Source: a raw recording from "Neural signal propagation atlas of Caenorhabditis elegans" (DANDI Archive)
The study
The authors activate single head neurons of immobilized, awake C. elegans one at a time with a cell-sized two-photon spot, usually about every 30 s, while imaging calcium across the head, to map how activity passes between neurons and compare this with the anatomical wiring.

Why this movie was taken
It is one excerpt of many such recordings, not chosen for what it shows, and may be uneventful. Young adult, wild-type background (AML462); neurons express nuclear GCaMP6s (brighter = more calcium) and the light-activated actuator GUR-3/PRDX-2. Left: fluorescence. Right: dF/F against the first 7 s, orange up, blue down, saturating at ±100%, each frame averaged with the one before. Small spots are neuronal nuclei; much larger blobs are probably not neurons. 119 frames, 2 per second, 0 to 58.99 s. Pulses: AIZR, 7.5–8.0 s (ring 55% from left, 31% from top of each panel); an unidentified neuron, 46.7–47.2 s (62%, 26%). The ring marks the aim from 3 s before, red during the pulse. Limits: maximum projection of about 25 planes, so depth is lost; no motion or bleaching correction; movement gives paired orange and blue edges; a flash only during a pulse may be laser artefact. Scale not recorded; orientation may be rotated or mirrored.

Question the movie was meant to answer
Does calcium change in the targeted neuron or in other neurons after each pulse, and if so where, when and in which direction?

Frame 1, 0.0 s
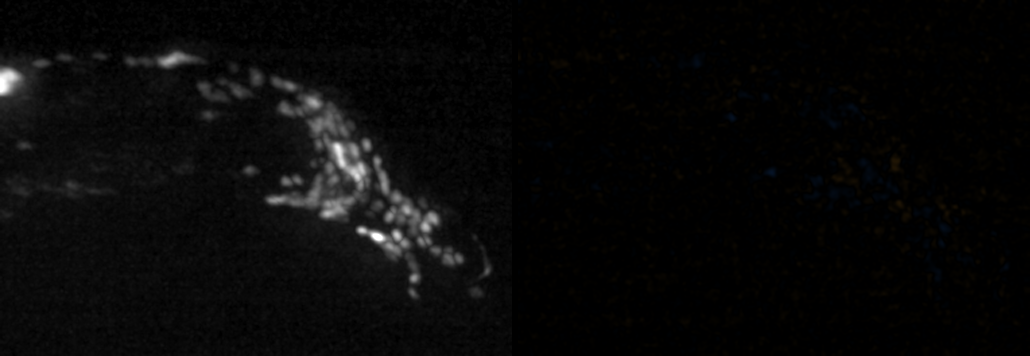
The young adult's head holds most of the animal's neurons, whose nuclei carry GCaMP6s, so each small bright spot reports calcium reaching a neuron's nucleus. The nuclei pack into ganglia around the nerve ring, where their processes exchange chemical synaptic, gap-junction and neuropeptide signals. The tapering end with its scattered forward nuclei is probably the nose; the sparse file running back from the head may be motor neurons of the ventral cord, and the far larger bright body at the posterior edge is probably not a neuron.

Many *C. elegans* neurons signal with graded potentials, so calcium can rise or fall smoothly. GUR-3 with PRDX-2 should let light depolarize one chosen cell, here first AIZR. From the published wiring, AIZ is an interneuron that receives sensory and first-layer interneuron input and contacts RIA, RIM and other head-control cells, so activating it tests whether those links carry a measurable signal in an awake worm.

No pulse has been given yet. The nuclei differ in brightness, which mixes resting calcium with expression level and overlapping depth. Against the 7 s baseline they show only faint, scattered rises and dips with no coordinated pattern, so the network is near its reference level, with any weak spontaneous activity hard to separate from noise.

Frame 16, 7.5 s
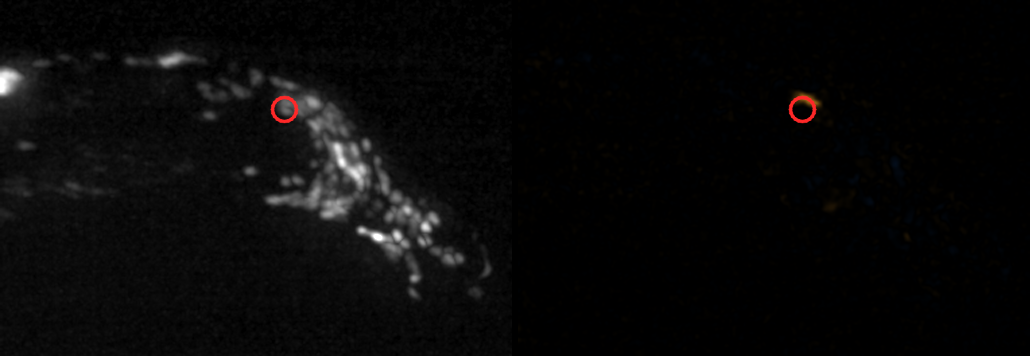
The network stays near its reference level until the pulse, and at pulse onset a sharp signal appears only beside AIZR. It is an elongated streak on the outer edge of the target, while the nucleus inside the ring shows no clear rise. It appears within one frame of the laser turning on, so it may be laser-excited fluorescence rather than calcium. GUR-3/PRDX-2 must first depolarize the cell, and calcium must then enter and reach nuclear GCaMP6s, which usually takes longer. A real AIZR response should outlast the pulse; a light artefact should vanish with it.

Elsewhere no coordinated response has begun. A faint rise among nuclei in the ganglion on the opposite side of the nerve ring was already present at 5 to 6 s, so the pulse did not cause it; it is probably weak spontaneous activity or slight movement. The scattered faint dips match the earlier flicker.

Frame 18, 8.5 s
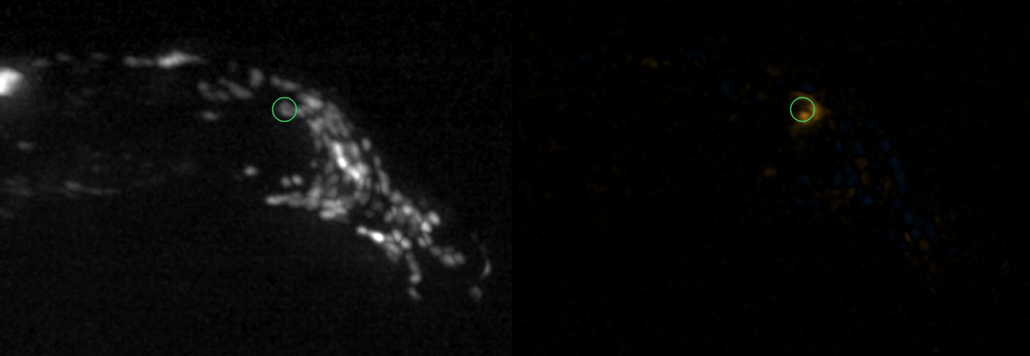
AIZR shows no clear calcium rise that outlasts the pulse. Its nucleus brightens sharply during the second half of the pulse, then falls back almost to its pulse-onset level within half a second of the laser turning off. Calcium-bound GCaMP6s usually decays over a second or more, so most of this flash is probably laser-excited fluorescence. The streak on the outer edge also disappears, supporting the earlier suspicion of an artefact. The dF/F signal still beside AIZR is partly carried over from the pulse by frame averaging, so a small calcium rise can be neither claimed nor excluded until later frames.

An isolated nucleus across the gap from AIZR shows a faint rise over the last two frames, too weak to call a response. Weak dips and rises mingle among the nerve-ring and forward ganglia, more likely slight movement than coordinated inhibition. No spread of activity from AIZR is evident so far, though synaptic or peptide effects could still emerge over the coming seconds.

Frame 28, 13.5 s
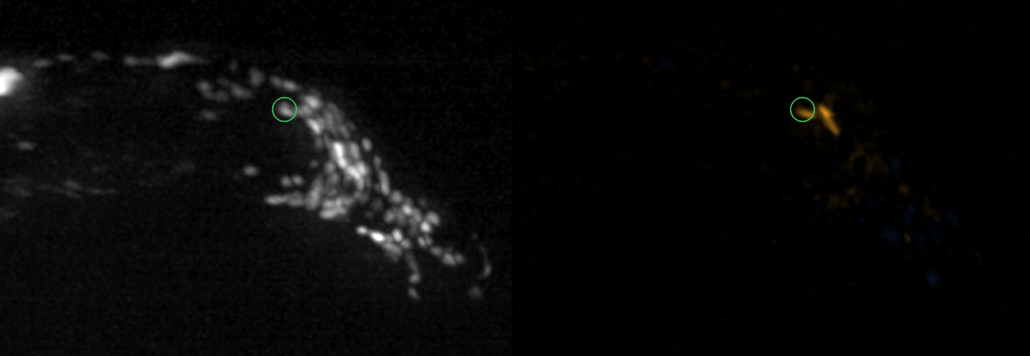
Calcium now rises after the pulse, first in a small structure pressed against AIZR on its nerve-ring side and then in AIZR itself. The laser flash has gone from AIZR by 8.5 s. The small structure is already brightening at 9.5 s and has more than doubled by 10.5–11.5 s, when AIZR shows only a 10–25% trace. AIZR then reaches about +60% by 13.5 s, and from about 12.5 s a second lobe farther toward the nerve ring starts a steep rise of its own, to about +90%. The growth over seconds, long after the light is off and without paired dips, argues against a laser artefact or movement.

GUR-3/PRDX-2 may be driving a slow depolarization that lets calcium build up. The structure touching AIZR also glowed during the pulse, so the edge of the spot may have excited it directly; it could instead be a coupled neuron, or part of AIZR if the signal includes cytoplasm or a process. Its lead over AIZR makes simple AIZR-to-neighbour transmission to it uncertain, and one pulse cannot exclude spontaneous activity.

A faint, diffuse rise appears near the nerve ring by 13.5 s, too weak to call spread. Scattered dips farther forward remain near flicker level.

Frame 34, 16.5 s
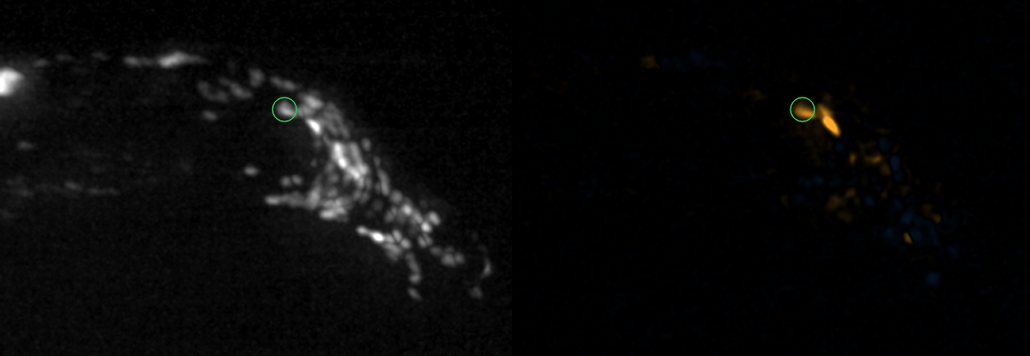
Calcium keeps building beside AIZR more than 8 s after the pulse, so the cells are in a sustained active state rather than a brief light-evoked transient. AIZR climbs from 14 s to about 15.5 s, roughly doubling its resting signal, then levels off or eases slightly. The neighbour changes unevenly: its forward end nearly triples and stands out as a bright nucleus in the raw signal, while its end nearest AIZR, which rose first, peaks at 15–15.5 s and weakens by 16.5 s. That split suggests two overlapping nuclei with different time courses, making it less likely that the neighbour is simply part of AIZR.

Persistent depolarization or recurrent excitation, through synapses or gap junctions, could sustain this calcium, but spontaneous co-activity remains possible.

Farther forward, the diffuse nerve-ring rise breaks into weak patches among dips. One nucleus on the ring's outer edge is about a quarter below its starting level, but it had been sinking since before the pulse, so it is not a response to AIZR. Mixed, partly paired signs suggest small tissue shifts, so neither wider spread nor inhibition is established.

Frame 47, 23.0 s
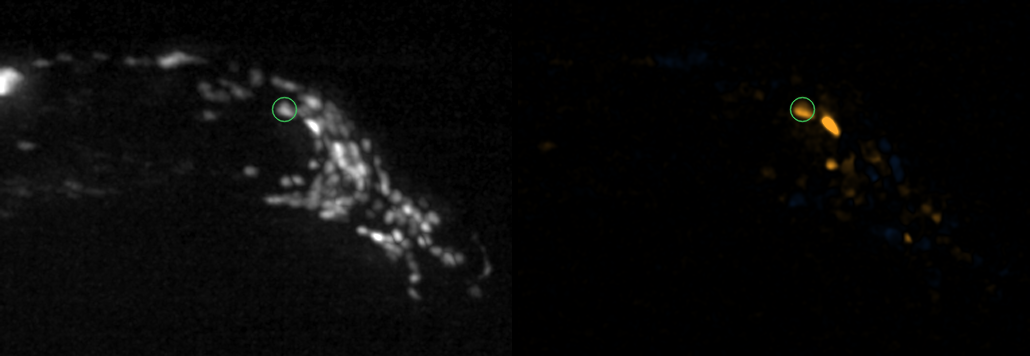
AIZR and its neighbour hold a calcium plateau about 15 s after the pulse, so their activity has become persistent. AIZR stays at about +130% from 17 to 22 s and eases by 23 s, while the neighbour stays near +200%. Sustained depolarization or mutual excitation could maintain this, but the frames cannot tell which. The end nearest AIZR follows another course: it holds near +140% until 21 s and falls to about +90% by 23 s while the forward end does not change. This supports two separate cells, a small early one touching AIZR and the larger, longer-lasting neighbour.

A further neuron now joins: a small nucleus on the inner edge of the nerve-ring ganglia is faint at 21 s, brighter at 22 s and distinct by 23 s, also emerging in the raw signal without a clear paired dip. That suggests real calcium entry, but a 13 s delay suits slow or indirect signalling, or spontaneous activity, better than a fast direct synapse.

Two nuclei farther forward rise weakly from about 20 s. In the opposite direction, a nucleus that was bright at rest in the nerve-ring ganglia has faded by about a fifth since 14 s with no clear paired rise. Its calcium may be falling, though a change in depth could also dim it.

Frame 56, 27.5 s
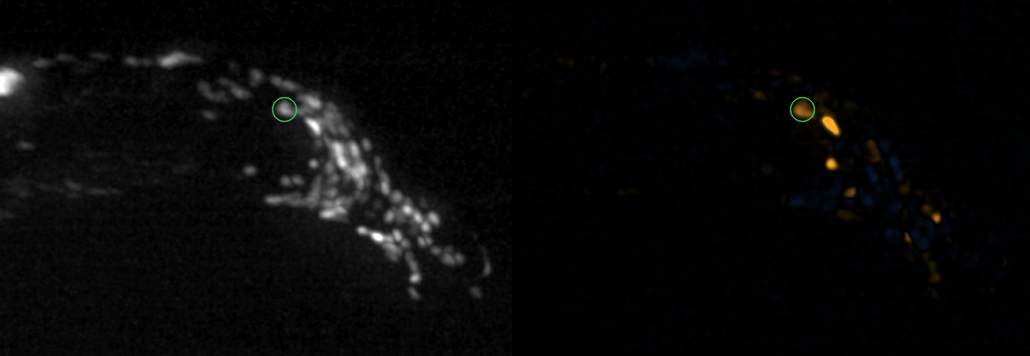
AIZR is slowly coming down almost 20 s after the pulse while its neighbour stays active, and the nucleus that joined on the inner edge of the nerve-ring ganglia now shares the persistent state. Averaged over 2 s, AIZR slips from about +135% at 21–22 s to +107% by 27–28 s beneath its flicker, so calcium entry may already be waning. The inner-edge nucleus keeps climbing, to roughly +180% around 26–27 s with no paired dip, so sustained calcium entry fits better than movement. The neighbour stays near +200%.

One more small nucleus, farther into the ganglia, emerges weakly by 25 s and is clearer at 27 s. Near the nose, a nucleus that had sunk below its starting level swings to about +30% between 24.5 and 27.5 s, perhaps a brief spontaneous or sensory event, or movement. Successive recruitment could reflect slow recurrent or peptide signalling, but these late cells could equally be following a spontaneous shift in network state; their lag does not support a fast direct synapse from AIZR.

Several nerve-ring and forward nuclei are now dimmer, but the typical nucleus is within about 2% of its starting level, so general bleaching does not explain them. The fading ganglion nucleus is down by more than a quarter. Falling calcium or local depth shift could do this, so inhibition remains unproven.

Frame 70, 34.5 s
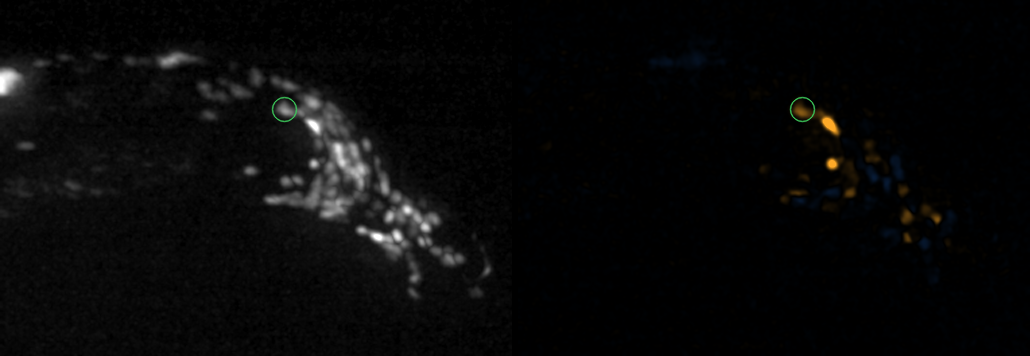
AIZR continues down while its strongest partners stay active, so the cells no longer move in parallel. Beneath its flicker AIZR falls from about +107% at 27–28 s to about +80% by 34.5 s. The neighbour stays near +190–200%, and the inner-edge nucleus is at its height, about three times its resting signal. Calcium in AIZR may be falling as depolarization wanes or calcium is cleared, while the others could be held up by their own excitability or other inputs; they do not seem to need AIZR at its peak.

The later small nucleus deeper in the ganglia stays weakly raised. A forward nucleus, faint around 30–32 s, becomes distinct by 33.5 s and persists. At 26 s after the pulse, spontaneous activity is at least as likely as a delayed effect of AIZR.

A diffuse rise beside the inner-edge nucleus and a thin streak bordering a dip appear late, probably through slight tissue shift. Shallow outer-edge dips hold steady, but two adjacent nuclei in the ganglia keep fading, each about a third below its start by 34.5 s, while nuclei beside them change little. That local loss fits falling calcium better than general bleaching; a change in depth is not excluded.

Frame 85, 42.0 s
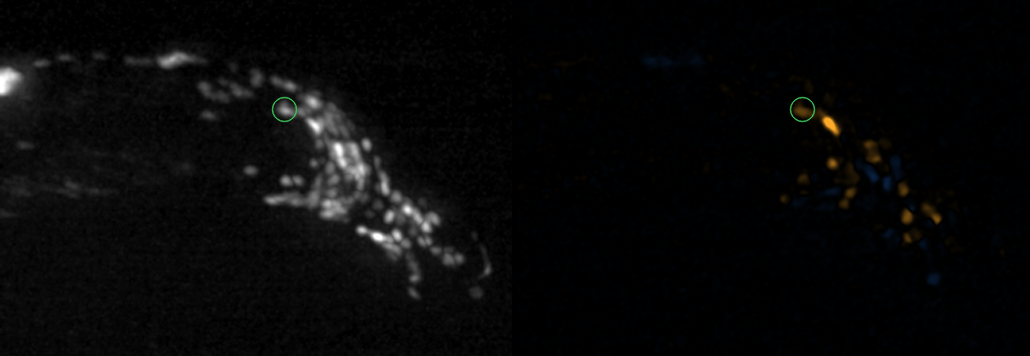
The persistent active state is now breaking up cell by cell, about 30 s after the pulse. The inner-edge nucleus stays near the display limit until 38 s, drops clearly by 39.5 s and keeps easing to 42 s, dimming in the raw signal too without a new paired rise. Calcium entry there has probably fallen as the cell repolarizes, letting pumps clear the ion. AIZR continues its slow decline to about +55% but stays well above baseline. Its neighbour has sagged only slightly, from about +200% to +180–185%, and its brightest part saturates in the raw view as well, so a larger fall could be hidden. These staggered declines argue against one shared drive ending abruptly.

A patch among the outer nerve-ring nuclei is clearer from 36 s, and several forward nuclei stay raised, but dips beside them leave tissue shift possible. The earlier thin streak has vanished, as expected for a shift. A small nucleus near the nose gradually dims, perhaps from lower calcium or drift, and the fading ganglion nucleus levels off about 40% below its start. The second pulse will therefore meet an already active network.

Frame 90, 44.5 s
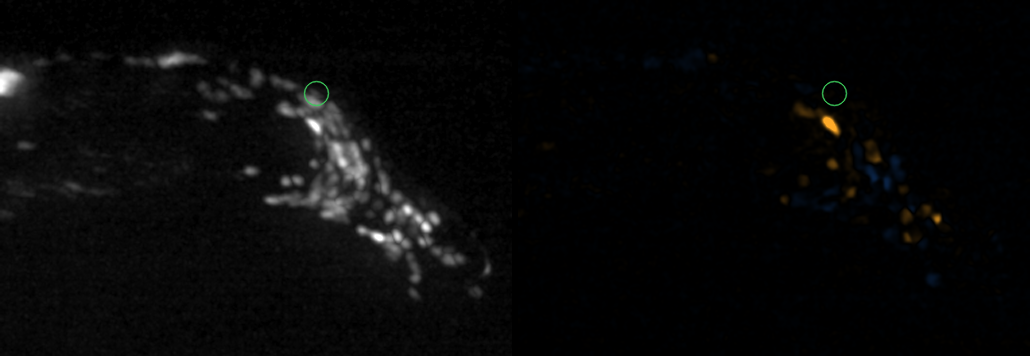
The network settles into a partial active state before the second pulse, with only weak new changes. AIZR stays near +50–60%, and the inner-edge nucleus keeps easing, to about +50–60%, so calcium clearance still outpaces entry there. The neighbour remains at the display limit and bright in the raw signal, with no more than a slow sag. It now outlasts its partners at high calcium, which fits sustained depolarization of its own or continuing input better than dependence on AIZR's level.

The most forward raised nucleus strengthens slightly from about 43 s, but neighbouring rises shrink or split beside new dips, so slight tissue shift could explain it. A dim nucleus far back in the file behind the head is up by about a third, and a narrow body deeper in the ganglia has begun to brighten by 10–20%. Both start before any second pulse, so they belong to ongoing activity or slow displacement.

The next target, marked from 44 s, lies just beyond AIZR and the neighbour and shows no clear rise inside the aim. It therefore starts near reference, although neurons close by are still active and could confuse a later response.

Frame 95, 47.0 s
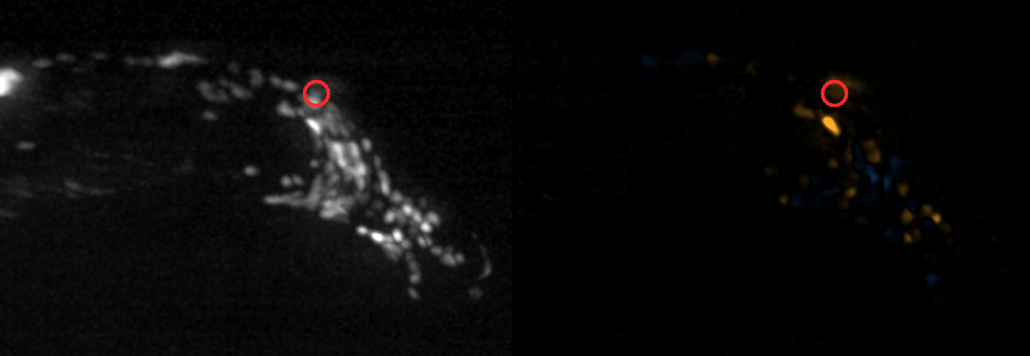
The second target has only just been lit, and it shows no response yet that can be called calcium. A weak, diffuse glow appears at 47.0 s, the first frame of the pulse, within the aim and spilling past the outer edge of the ganglion, where no distinct nucleus lies. This resembles the outer-edge streak during the AIZR pulse, so laser-excited fluorescence is the likelier source. A brighter nucleus on the inner margin of the aim is unchanged. The frame averaging also dilutes any onset, and AIZR's own rise took seconds to become clear, so the test is whether a signal persists and grows once the light is off.

The earlier active state continues beneath the pulse. The neighbour stays at the display limit and AIZR weakly raised, while the inner-edge nucleus may be fading slightly, consistent with slow calcium clearance. Some rises were already under way before the light came on: the narrow body deeper in the ganglia is about a quarter above its start by 46–47 s, and two dim nuclei well back in the file are up by about half. The new target cannot have caused these. They may be spontaneous activity or slow displacement, and no recruitment by the target is evident.

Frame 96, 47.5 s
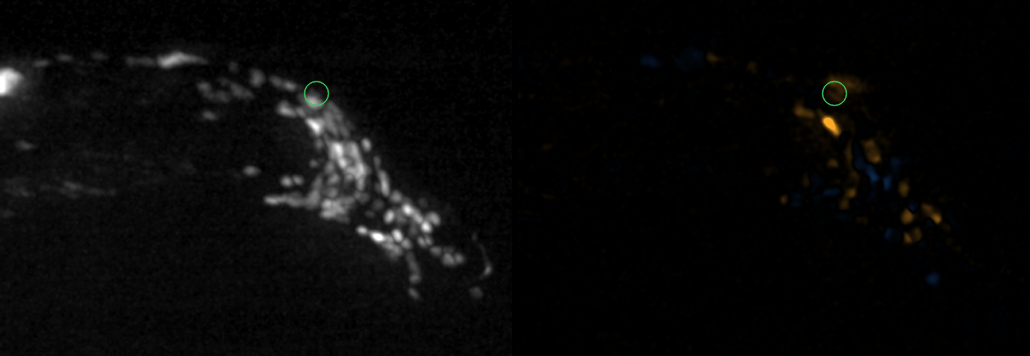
The second target still shows no calcium response that can be separated from the light. The haze spilling past the outer edge of the ganglion at 47.0 s is essentially gone from the raw signal at 47.5 s, just after the pulse. Its remaining dF/F glow is expected from averaging with the lit frame. This quick loss supports laser-excited fluorescence, because calcium-bound GCaMP6s normally decays more slowly. The nucleus at the edge of the aim does not clearly brighten, but a delayed rise like AIZR's remains possible.

The older active state continues unevenly. The inner-edge nucleus dims further in the raw signal and its rise is almost lost, consistent with continued calcium clearance, which began before this pulse. AIZR stays weakly raised. The neighbour remains at the display limit, and its duller, broader raw signal is within its usual frame-to-frame variation. The narrow body deeper in the ganglia is still slowly brightening beside a fading one, a trend that began before the pulse, so no spread from the new target is established.

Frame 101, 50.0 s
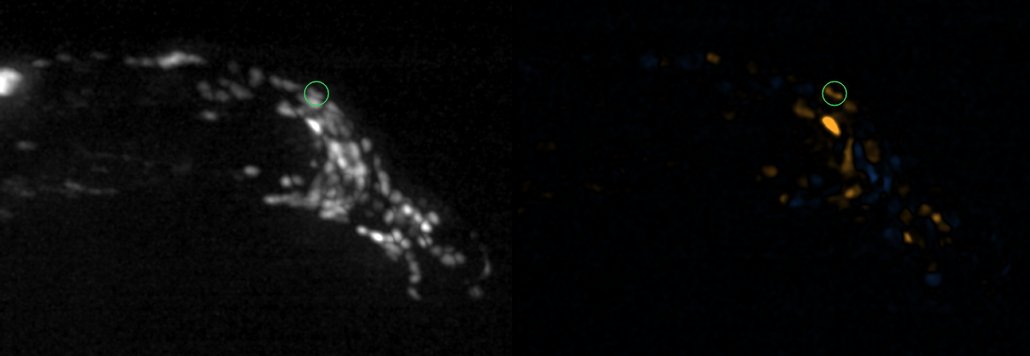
The second target now shows a delayed rise that may be calcium. The laser glow has gone by 48.0 s and a trace appears at 48.5–49.0 s, reaching roughly double the resting signal at 50.0 s. This dark gap separates the rise from the light artefact and recalls AIZR's slow onset, as expected if GUR-3/PRDX-2 builds depolarization gradually. The signal is a thin curve near the centre of the aim; the brighter nucleus on the aim's inner margin is still unchanged, so the cell that responds is the dimmer one. A slight shift could still contribute to so narrow a shape.

Deeper in the ganglia, a compact nucleus rises by about half at 49.5–50.0 s, within about a second of the target's onset, too close for a clear order. The isolated nucleus across the gap from AIZR flickers up at 50.0 s. The narrow body deeper in the ganglia has been climbing since about 43 s while the body beside it fades, so its rise did not start with this pulse.

AIZR stays weakly raised. The neighbour remains at the display limit and is sharp again in the raw signal, so a sharp early fall is not supported.

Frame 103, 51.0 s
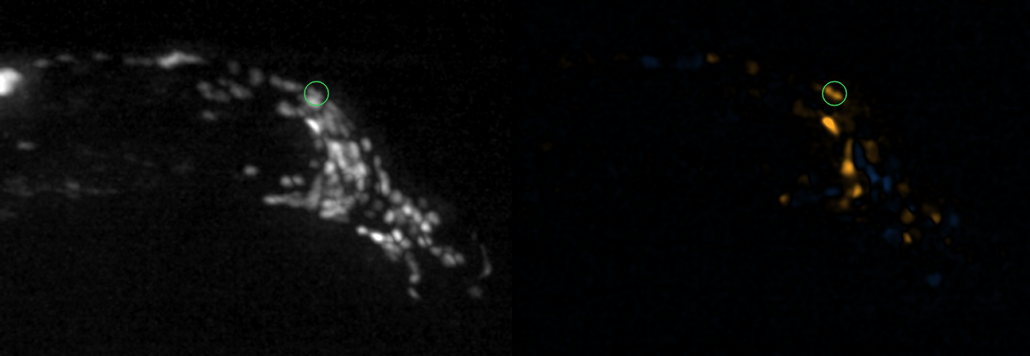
The second target's delayed rise persists and strengthens through 51.0 s, almost 4 s after the light ended, making a calcium response more plausible. It now stands at more than twice the resting signal. Slow depolarization through GUR-3/PRDX-2 could build it, as proposed for AIZR. The signal remains a narrow, two-lobed band rather than a filled nucleus, so tissue shift is not excluded. A dim nucleus adjoining it on the side away from the nose has also begun to rise, by about 40%.

The compact nucleus deeper in the ganglia more than doubles by 51.0 s at a fixed place, separate from the narrow body above it, so local calcium entry is likely. It began within about a second of the target, which would allow indirect signalling, but spontaneous activity fits as well.

AIZR fades towards baseline, and its neighbour's near-saturated area shrinks as its raw signal dulls, perhaps because calcium is being cleared. The neighbour has dulled and recovered before, so this may not last. The isolated nucleus across the gap loses its rise by 51.0 s, so its earlier brightening was probably flicker rather than spread.

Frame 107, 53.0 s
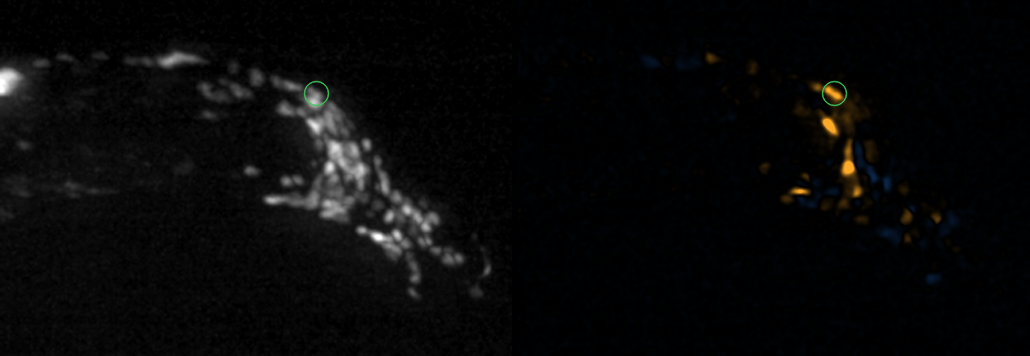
The second target's calcium rise is now building steadily, nearly 6 s after its pulse. The two-lobed band brightens through 51.5 and 52.0 s, then partly fuses and approaches the display limit by 53.0 s, at close to three times its resting signal. Its fixed position and progressive growth, without a strong paired dip, make slight tissue shift a weaker explanation. GUR-3/PRDX-2 may be driving slow depolarization, as proposed for AIZR, although one pulse cannot exclude spontaneous activity.

The adjoining nucleus on the side away from the nose has now doubled, about 2 s behind the target, and the brighter nucleus on the aim's inner margin is up by about a quarter. These could be coupled to the target, caught by the edge of the spot, or independently active.

The compact nucleus deeper in the ganglia also strengthens unevenly to near the limit, so calcium entry is likely there too. Indirect drive from the target remains possible but unproven. Across the ganglia, a thin streak appears abruptly at 52.5 s beside a dip, better explained by movement than recruitment.

AIZR stays only weakly raised. Its neighbour remains near the limit while its raw signal fluctuates, so sustained clearance is not established.

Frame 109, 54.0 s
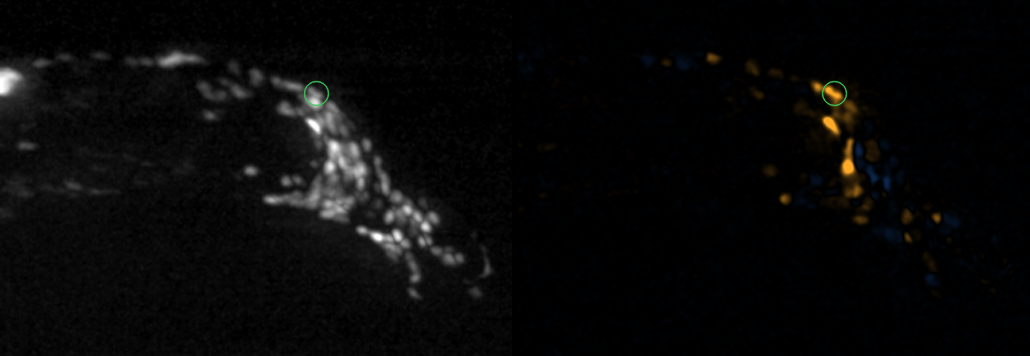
The second target now holds high calcium almost 7 s after its pulse. Its two-lobed band stays near the display limit with little further growth, so calcium entry and clearance may be approaching balance, although saturation could hide a slow rise. The adjoining nucleus on the side away from the nose, already doubled at 53.0 s, approaches three times its resting signal at 54.0 s. The brighter nucleus on the aim's inner margin also climbs, to about +50%, and a patch between the target and the nerve ring is up by almost 90%, though diffuse. These cells could be coupled to the target, caught by the edge of the spot, or independently active.

The compact nucleus deeper in the ganglia keeps its high calcium. AIZR's neighbour dulls at 53.5 s and is bright again by 54.0 s, so a sharp clearance remains unsupported.

The thin streak across the ganglia disappears by 53.5 s, as expected for movement. A compact spot at its tip outlasts it at about +85%, with only faint dips nearby, so calcium entry there is possible, although its jump coincided with the streak.

